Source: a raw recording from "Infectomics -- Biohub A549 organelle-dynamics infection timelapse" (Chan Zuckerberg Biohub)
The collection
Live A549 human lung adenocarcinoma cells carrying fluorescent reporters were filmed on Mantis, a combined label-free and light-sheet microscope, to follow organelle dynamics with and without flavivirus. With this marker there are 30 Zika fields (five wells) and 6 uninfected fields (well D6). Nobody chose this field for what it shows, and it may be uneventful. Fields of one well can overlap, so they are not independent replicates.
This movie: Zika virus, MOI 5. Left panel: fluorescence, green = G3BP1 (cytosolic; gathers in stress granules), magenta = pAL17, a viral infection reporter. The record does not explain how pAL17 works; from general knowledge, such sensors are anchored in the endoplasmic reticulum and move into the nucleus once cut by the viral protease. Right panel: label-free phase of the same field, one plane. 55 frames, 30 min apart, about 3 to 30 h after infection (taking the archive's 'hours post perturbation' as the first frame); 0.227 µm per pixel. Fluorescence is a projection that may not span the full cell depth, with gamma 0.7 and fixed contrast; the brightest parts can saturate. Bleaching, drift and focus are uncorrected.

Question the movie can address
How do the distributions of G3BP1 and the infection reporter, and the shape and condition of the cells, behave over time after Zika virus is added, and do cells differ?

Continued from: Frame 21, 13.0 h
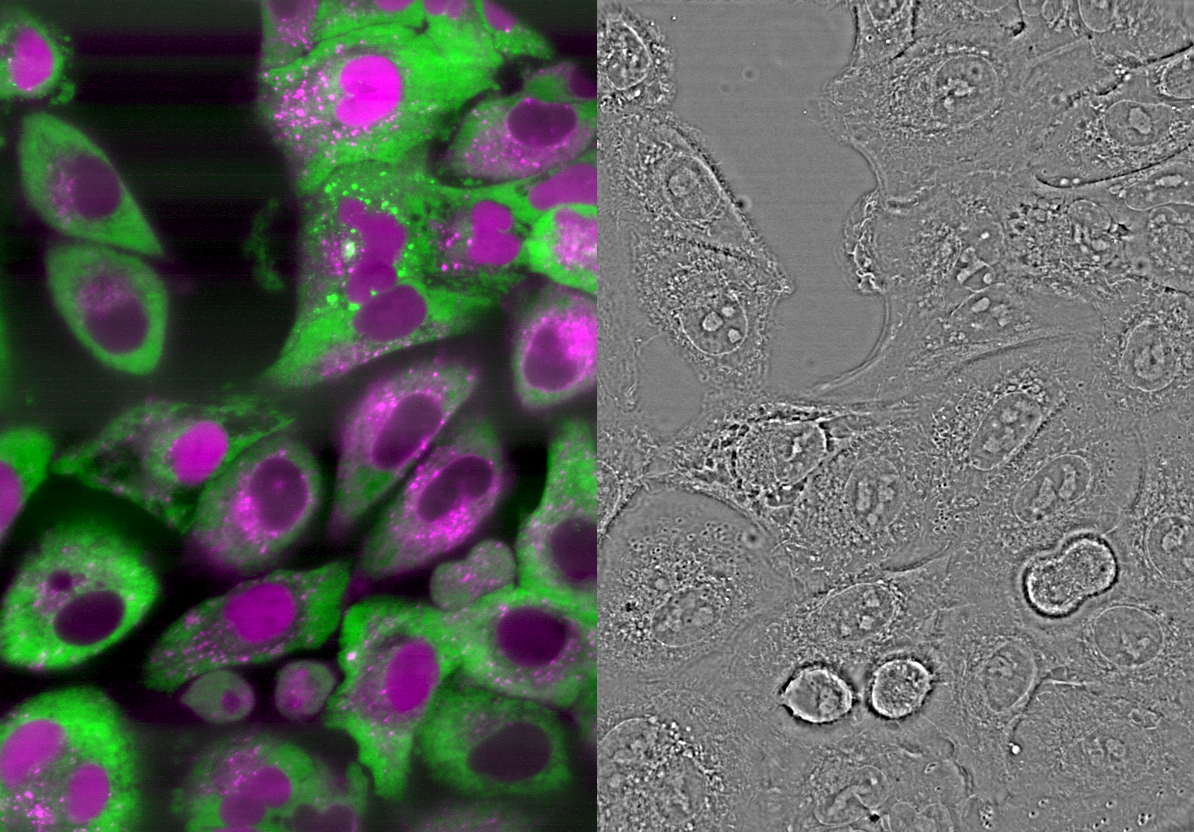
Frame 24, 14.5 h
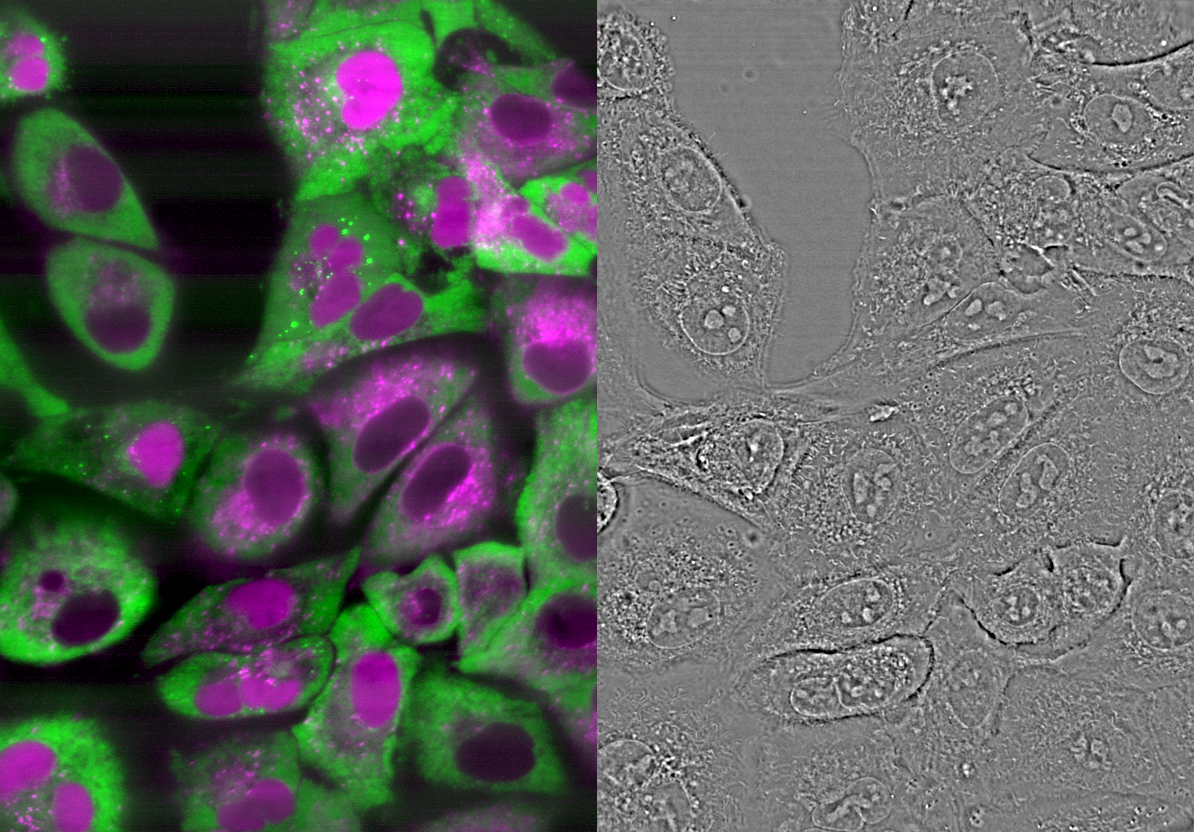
G3BP1 condensation is proving dynamic and is spreading to more cells. In the daughter with the lobed nucleus, granules thin to a handful by 14.0 h as diffuse G3BP1 becomes smooth again, but more are present by 14.5 h. Such turnover within half an hour supports stress granules over permanent aggregates, probably with translation initiation partly recovering and failing again.

The injured left-hand cell re-spreads: its lacy G3BP1 becomes more even, though dim, by 14.0 h, and small granules appear and persist. Its phase texture stays coarse, so recovery is only partial. Granules in a cell long bright for nuclear pAL17 strengthen a link to infection, though injury alone could trigger them. The mottled neighbour of the lobed-nucleus cell opens cavities, and by 14.0–14.5 h a patch of its G3BP1 gathers beside the nucleus.

The compact cell's daughters regain nuclear pAL17 by 13.5 h, consistent with nuclear import of a released reporter after mitosis. Still joined by a narrow neck at 14.0 h, they share one outline around two nuclei at 14.5 h, suggesting failed cytokinesis; tightly apposed daughters remain possible. The triangular cell's daughters instead spread separately. Several pAL17-rich neighbours still keep darker nuclei and diffuse G3BP1.

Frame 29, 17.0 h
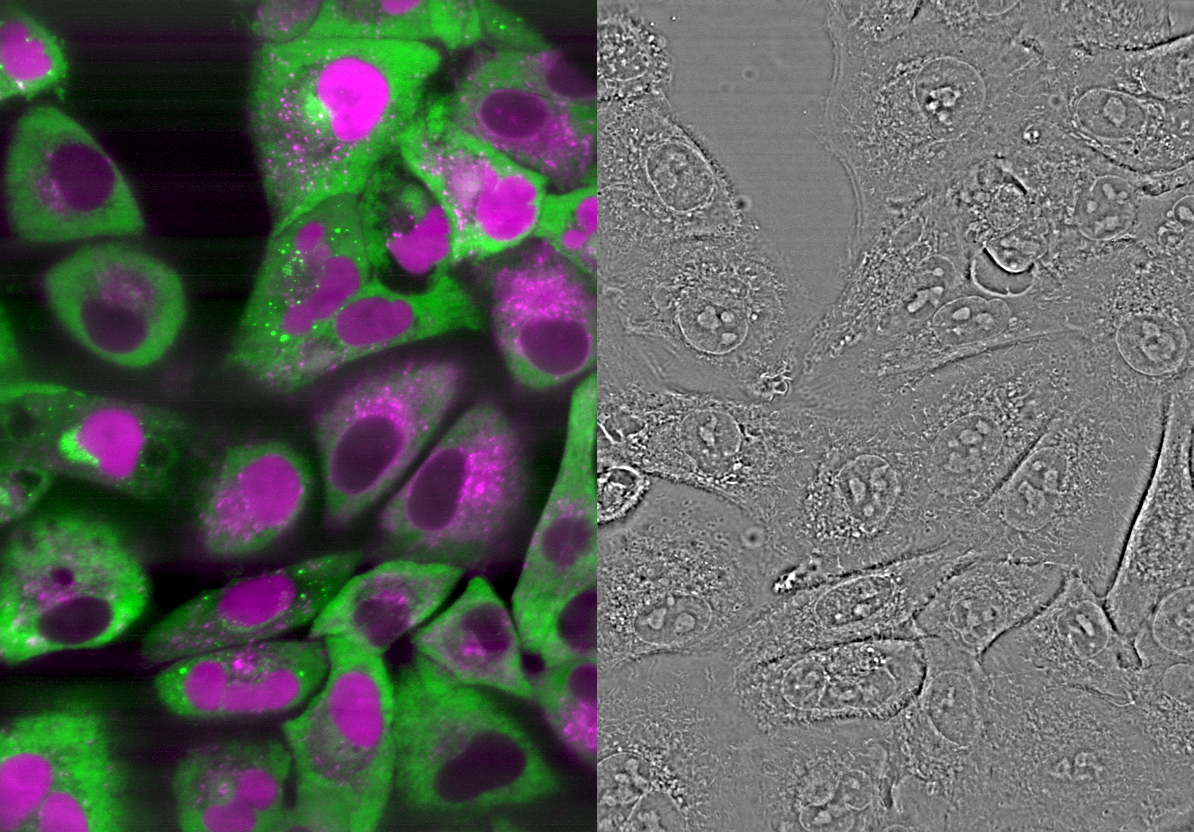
Another cell has moved pAL17 into its nucleus, the clearest relocation so far. In the cell immediately right of the injured left-hand cell, the nucleus is still only level with its cytoplasm at 14.5 h; it nearly doubles in brightness by 17.0 h while the cytoplasmic pool falls by almost half. Opposite changes in the two pools, with two neighbours still dark, favour cleavage and import over overlap, if pAL17 is a protease sensor.

G3BP1 condensation keeps fluctuating: the lens-shaped cell above the binucleate cell forms large granules at 16.0 h, which by 16.5–17.0 h have given way to small, dimmer ones. The binucleate cell's granules wane, and the lobed-nucleus cell regains larger ones. All have pAL17-bright nuclei, supporting an infection-linked, fluctuating translation block.

In the left-hand cell, G3BP1 instead gathers into a juxtanuclear crescent from 15.5 h while its periphery dims; a weaker patch appears in the large upper cell. This may be G3BP1 drawn to viral replication sites: in other Zika-infected cells it overlaps double-stranded RNA (PMC6613768), and in A549 cells replication vesicles can cluster on one side of the nucleus (PMC13288479). Cytosol displaced by vacuoles remains possible. The mottled cell of the upper cluster shrinks and vacuolates further, probably injured.

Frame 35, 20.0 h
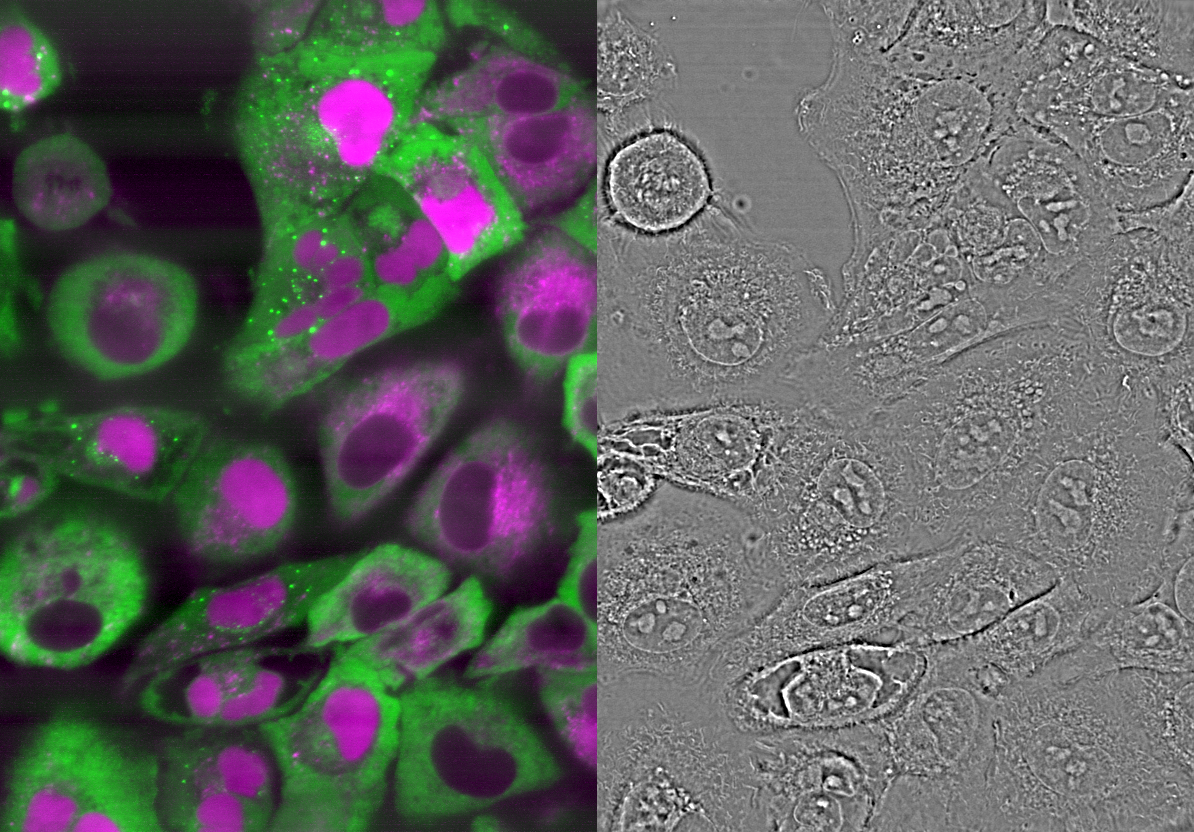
Two cells with pAL17-bright nuclei trade a smooth juxtanuclear G3BP1 pool for granules. The injured left-hand cell loses its crescent by 17.5 h and carries more scattered granules from 18.0 h. The large upper cell keeps a smooth patch to 19.5 h; at 20.0 h, within one 30-min interval, the patch dims and breaks into fine puncta at the same site while granules appear across the cytoplasm. So rapid a change suggests a reversible pool giving way to condensates as translation stalls. Elsewhere, G3BP1-dependent condensation of Zika RNA, enhanced by limited translation initiation, correlates with disrupted replication organelles (PMC10830107), so loss of a replication-site pool is conceivable. The lobed-nucleus cell keeps its granules throughout.

Vacuolation also proves reversible in one cell: the upper-cluster cell I called injured refills with G3BP1 from 18.5 h, keeping a juxtanuclear patch. The binucleate cell instead swells large cavities from 19.0 h, squeezing G3BP1 into a thin rim. This resembles the ER-derived, paraptosis-like vacuolation reported for Zika (PMC9555206), though its outline remains intact.

The upper-left cell, dark-nucleated until 19.0 h, rounds by 19.5 h; dark bars within its G3BP1 suggest mitotic chromosomes. Several pAL17-rich neighbours still keep dark nuclei and diffuse G3BP1.

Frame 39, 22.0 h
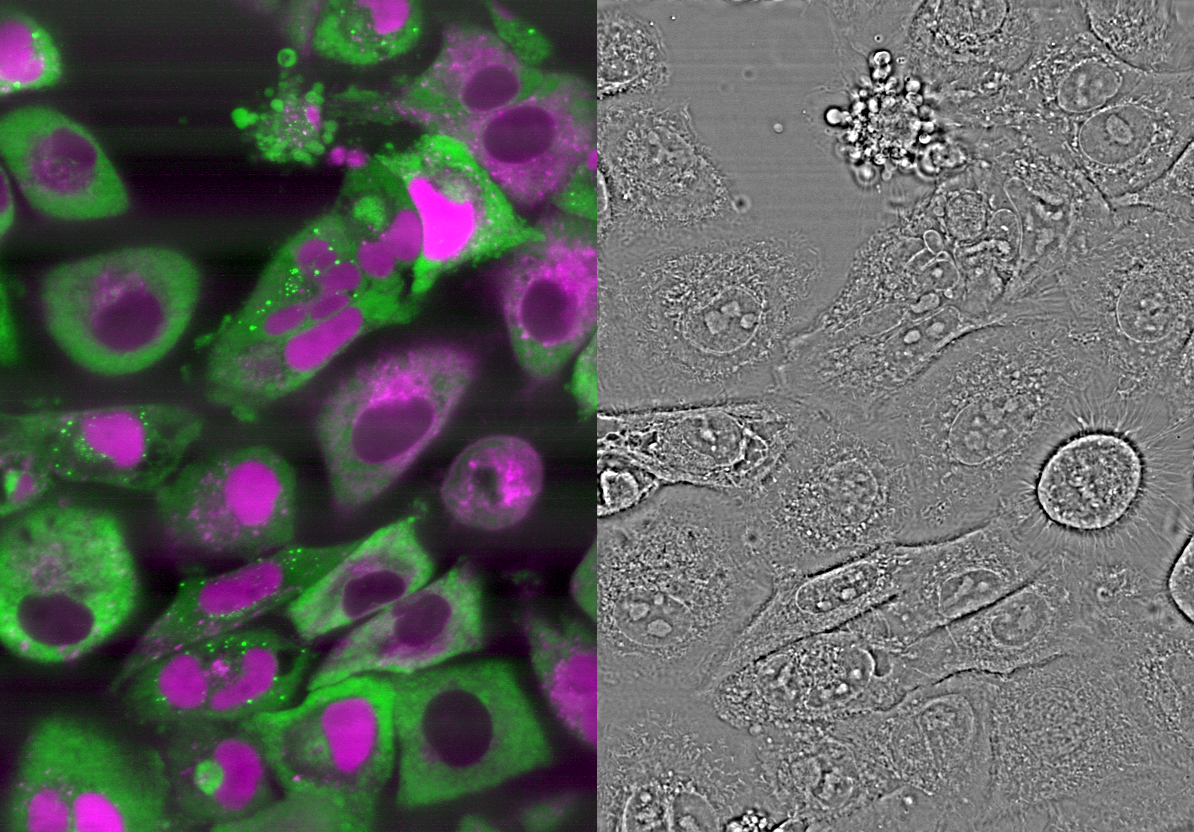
The large upper cell, one of the first to brighten for nuclear pAL17, collapses and is probably starting to die. It is still spread with an intact nucleus at 21.5 h, but by 22.0 h it has shrunk into a cluster of G3BP1-filled blebs, with its intense nuclear pAL17 out of view and only small reporter-containing bodies left. Such abrupt, whole-cell blebbing fits caspase-driven collapse, though nothing here reports caspases. Its juxtanuclear G3BP1 stayed a cluster of fine puncta through 21.0 h, then brightened at 21.5 h with granules still present, so pool and granules are not a one-way sequence.

The binucleate cell recovers: its cavities shrink from 21.0 h, and by 22.0 h G3BP1 refills the cytoplasm with scattered granules. Its vacuolation was thus reversible, weakening a terminal paraptosis reading.

The upper-left cell divided by 20.5 h into daughters with dark nuclei. A pAL17-rich, dark-nucleated cell at right rounds at 22.0 h with retraction fibres and a dark centre, probably entering mitosis. Low nuclear pAL17 still accompanies health and division.

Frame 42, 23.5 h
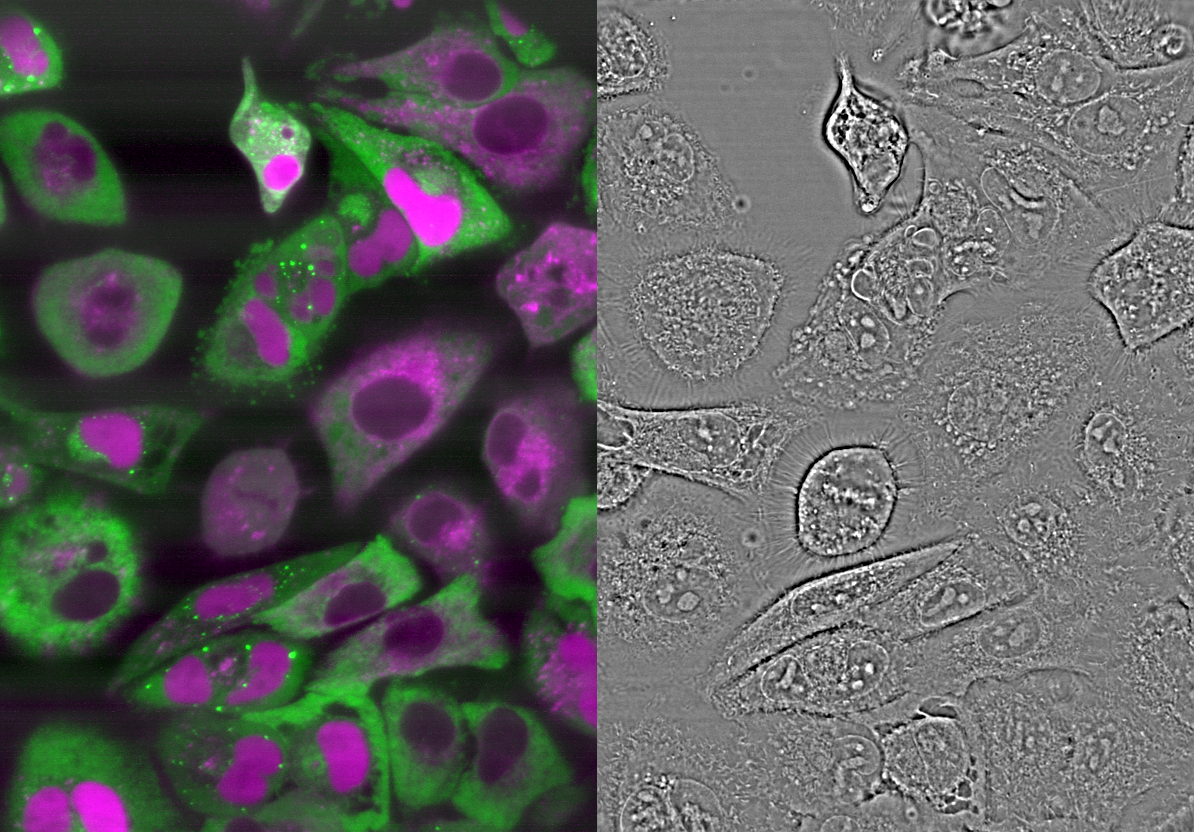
The collapsed large upper cell partly reorganises before its fate is settled. Its blebs draw in from 22.5 h, and from 23.0 h a compact, G3BP1-rich cell sits in its place with pAL17 concentrated in a small round nucleus plus a fragment. Its nucleus had probably left the sampled depth, or nuclear retention returned; the cell remains shrunken and probably badly damaged. At the top edge, a granule-bearing cell with a pAL17-bright nucleus retracts and breaks into blebs by 23.5 h, a second collapse in a cell with relocated reporter.

The cell right of the injured left-hand cell, which moved pAL17 into its nucleus after 14.5 h, enters mitosis. Its nuclear pAL17 disperses through the cell at 23.0 h, and by 23.5 h a dark chromosome band crosses it. The nuclear reporter is thus largely soluble, as a cleaved fragment should be, and relocation does not block mitotic entry.

Two dark-nucleated cells divide, while the right-edge pAL17-rich cell contracts, probably entering mitosis. One new daughter carries tiny G3BP1 granules from 23.0 h despite its dark nucleus, loosening their link to reporter relocation. The lobed-nucleus cell keeps its granules as its margin blebs.

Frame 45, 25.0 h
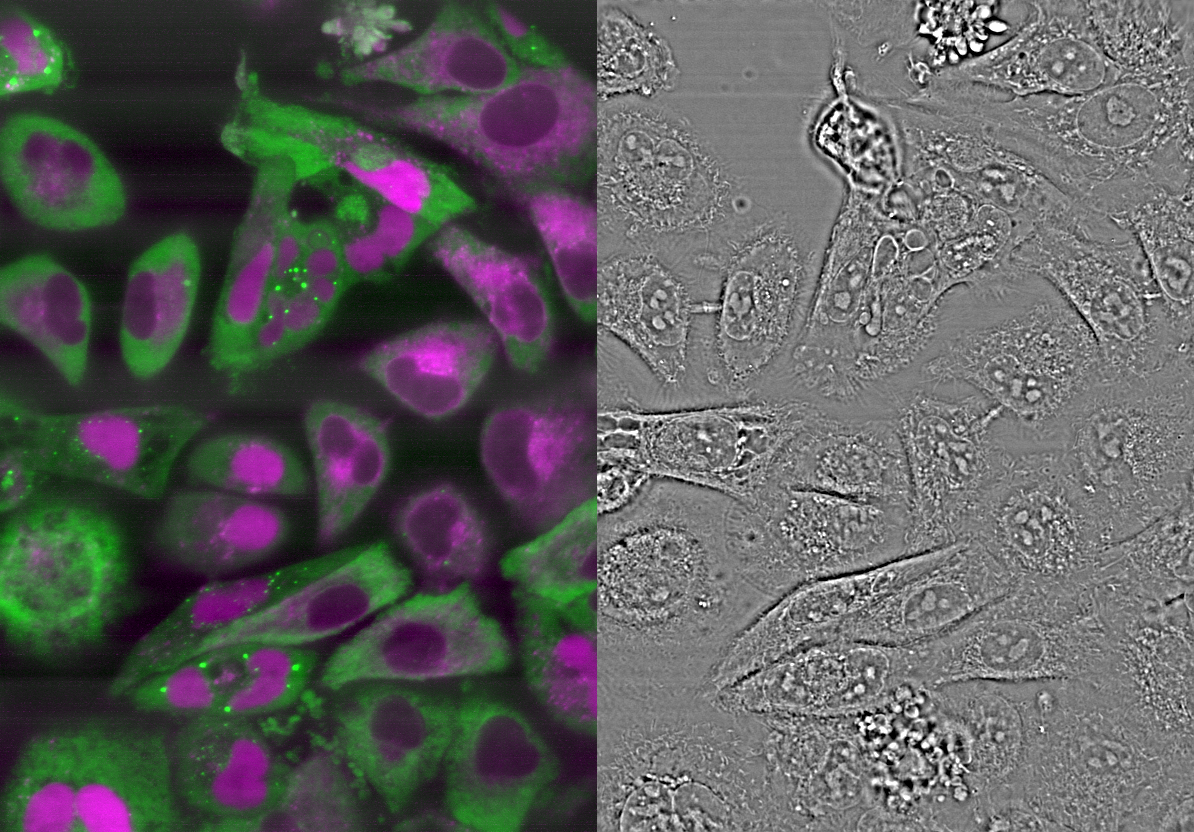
The mitotic cell beside the injured left-hand cell completes division with its reporter state intact: it elongates at 24.0 h, forms two daughters by 24.5 h, and by 25.0 h both nuclei have concentrated pAL17 again. Three dark-nucleated cells (the left-hand, central and right-edge ones) also divide, yet their daughters keep dark nuclei with pAL17 beside them. Envelope breakdown alone therefore does not put the reporter in the nucleus; re-import in only one lineage supports a cleaved, import-competent fragment, if pAL17 is a protease sensor.

A lower cell with a pAL17-bright nucleus retracts at 24.0 h, then collapses into clustered blebs with its nuclear signal gone by 24.5 h, probably apoptosis. The shrunken upper cell loses nuclear pAL17 by 24.5 h and most G3BP1 by 25.0 h, though its refractile body remains: membrane leakage is likely, but lifting out of the sampled depth is possible. Its recovery was thus brief at best.

The injured cell's G3BP1 crescent fades again, leaving small granules; the lobed-nucleus cell keeps its own.

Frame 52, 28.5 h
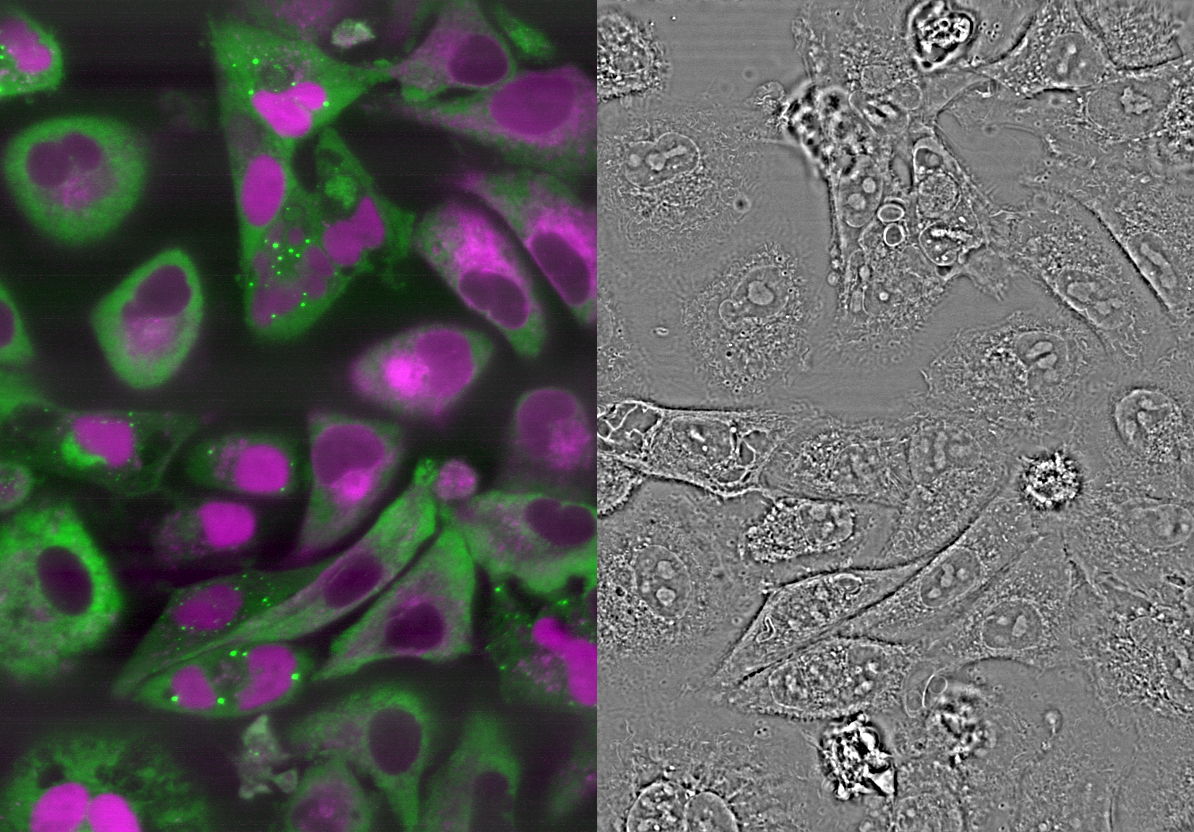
More cells are dying, and death no longer tracks only with relocated reporter. The lower cell with a pAL17-bright nucleus, beside the earlier apoptotic body, still holds its nucleus at 26.0 h, then collapses by 26.5 h and loses most of its nuclear signal. A small pAL17-rich cell with a dark nucleus collapses into blebs by 26.0 h and stays a refractile ball. It is the recently divided daughter that carried tiny G3BP1 granules at 23.0–24.0 h, so a stress response preceded its death by about 2–3 h without visible relocation: infection below the reporter's detection, a faulty division or another stress could each explain it.

Several formerly dark nuclei, in the centre and at upper right, gradually brighten toward their cytoplasmic level while neighbours stay dark. If pAL17 is a protease sensor, this may be late-onset cleavage, though flatter nuclei or overlap could contribute.

G3BP1 granules appear from 25.5 h in the pAL17-bright cell at the top of the upper cluster and later in one daughter of the pAL17-positive division; its sister shrinks and coarsens. The injured left-hand cell regains its juxtanuclear crescent from 27.5 h with granules still present, so the two G3BP1 pools coexist. A lower-left cell with paired bright nuclei becomes cavity-filled, probably vacuolating.

